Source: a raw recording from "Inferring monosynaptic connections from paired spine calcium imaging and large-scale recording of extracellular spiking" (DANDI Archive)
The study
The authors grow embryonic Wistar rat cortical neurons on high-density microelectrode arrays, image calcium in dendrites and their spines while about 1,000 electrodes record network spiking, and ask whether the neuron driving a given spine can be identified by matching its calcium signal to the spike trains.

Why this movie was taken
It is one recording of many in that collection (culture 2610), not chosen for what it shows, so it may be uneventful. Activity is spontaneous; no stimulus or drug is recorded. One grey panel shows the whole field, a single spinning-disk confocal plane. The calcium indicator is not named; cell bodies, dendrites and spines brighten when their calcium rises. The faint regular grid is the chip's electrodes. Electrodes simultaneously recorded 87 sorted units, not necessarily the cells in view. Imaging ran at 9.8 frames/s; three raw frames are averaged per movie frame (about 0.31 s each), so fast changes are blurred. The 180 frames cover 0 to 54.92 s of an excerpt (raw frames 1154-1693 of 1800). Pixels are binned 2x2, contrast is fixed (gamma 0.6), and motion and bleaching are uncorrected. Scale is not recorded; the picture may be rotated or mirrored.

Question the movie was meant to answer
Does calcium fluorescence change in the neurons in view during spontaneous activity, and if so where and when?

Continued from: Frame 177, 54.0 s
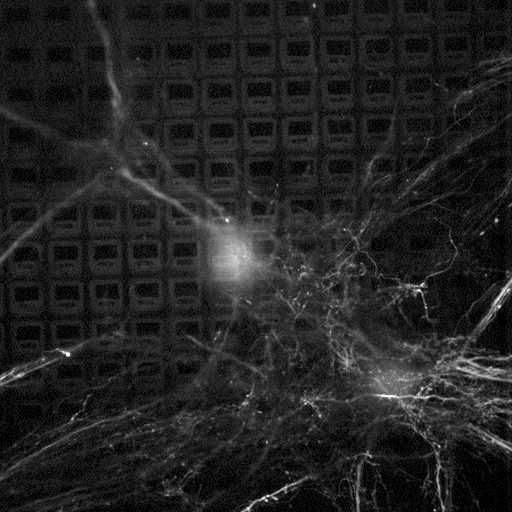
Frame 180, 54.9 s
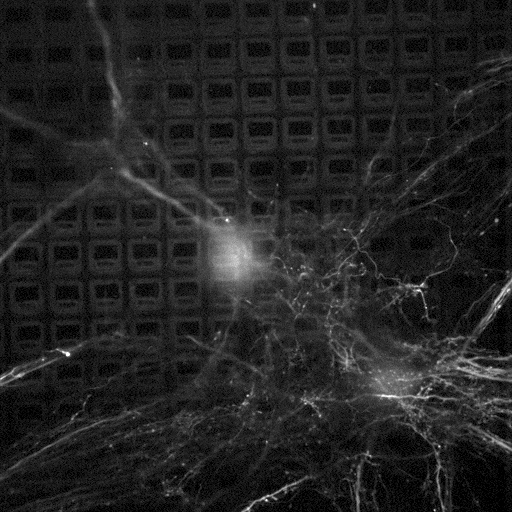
The network stays quiet as the excerpt ends, and the last calcium from the burst at 53.1 s is slowly being cleared. Beads and fine branches in the mesh dim slightly further, with no new shared rise. Since 1.8 s of quiet lies within the earlier spacing between bursts, it does not mean that the activity has stopped.

The long fibre fades most clearly, both along its thinner stretches and in the thick segment, where the brightest part shortens gradually through 54.9 s. That segment's brightness at 54.0 s was therefore partly leftover calcium, although some resting fluorescence remains. The diffuse patch and the curved process at the dark gap hardly change.

The large neuron's soma and main dendrites sit at their lowest levels of the movie, partly through slow bleaching. Overall, calcium changes spontaneously here in network bursts and in the large neuron's own firing, which only partly overlap: it fired with little network activity near 0.9, 33.4, 38.0 and 41.1 s, and stayed nearly silent in strong bursts such as the one at 53.1 s. One bead at 30.7 s changed on its own, but whether it is a spine is unknown.

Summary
This cultured cortical network probably works as a recurrently excited circuit: spikes spread through shared axons, open calcium channels in many cells, then stop, and pumps and buffers clear the calcium. It was active throughout. Calcium rises accompany all 26 population peaks recorded by the electrodes, which came 0.7–3.7 s apart (median 2.1 s). Most rose within 0.3–0.6 s, and fine neurites lost half their signal in about 0.3–0.5 s.

The rises are carried by cell groups that overlap only partly. Thin beaded fibres join most network bursts. A probable second, out-of-focus neuron, with smooth dendrites and thick bundles, rises most at 15.0–16.9, 20.6 and 53.1 s. The large neuron, with the curved process and branched cluster at the dark gap probably part of its arbor, fires strongly near 0.9, 33.4, 38.0 and 41.1 s, when the network does little. It also joins bursts at 5.5, 10.4, 12.6, 20.6, 29.5, 42.3 and 47.2 s, but hardly those at 16.9, 49.1 and 53.1 s. Its dendrites and soma clear quickly after one event, but over about a second or more after repeated firing.

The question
Calcium fluorescence does change during spontaneous activity, across the mesh, bundles and long fibre, and in at least the large neuron. The electrode grid and silent fibres keep their contrast during the large neuron's events, so a focus shift does not explain them; slow bleaching lowers the baseline slightly. Most bead and spine changes are shared with a burst or with the parent dendrite, so they cannot be assigned to one input by eye. A few local events do occur between bursts: a bead at the field's edge at 4.3 s, a bead in the mesh at 30.7 s and beads along one thin fibre at 35.9–36.5 s. Whether the single beads are spines or boutons is unknown, and no event has been linked here to a presynaptic unit.

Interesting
First, the large neuron often fires most when the network fires least. Its dendrites rose strongly with only 173, 102, 126 and 81 spikes per 0.25 s on the electrodes (0.5, 5.3, 33.4, 41.0 s), and at 38.0 s with no listed population peak, yet little with 499 and 484 spikes (16.8, 52.9 s). It may be driven by a small subgroup, or be inhibited or depolarization-blocked in big bursts. I am confident of the dissociation, though it also joined strong bursts at 10.4, 12.6 and 20.6 s, and not of the cause. Patch recording from that cell, and blocking GABA-A receptors, would test it.

Second, the bead at 30.7 s brightened as strongly as it does in large bursts while its surroundings stayed flat. It rises with the second neuron's events, not with the large neuron's, so it may be a spine on another cell or a bouton of an active axon. Confidence in the event is high, in its identity low. Matching its full trace to single-unit spike trains, with dendrite or axon labelling, would help.

Third, the long fibre leads some partial events, at 39.3 and 51.5 s, together with a spiny dendrite in the lower culture that tracks it. One cell probably joins small bursts readily, perhaps through stronger input or higher excitability. I am fairly sure of the difference, but not of its cause; filling the cell and recording its synaptic input would test it.

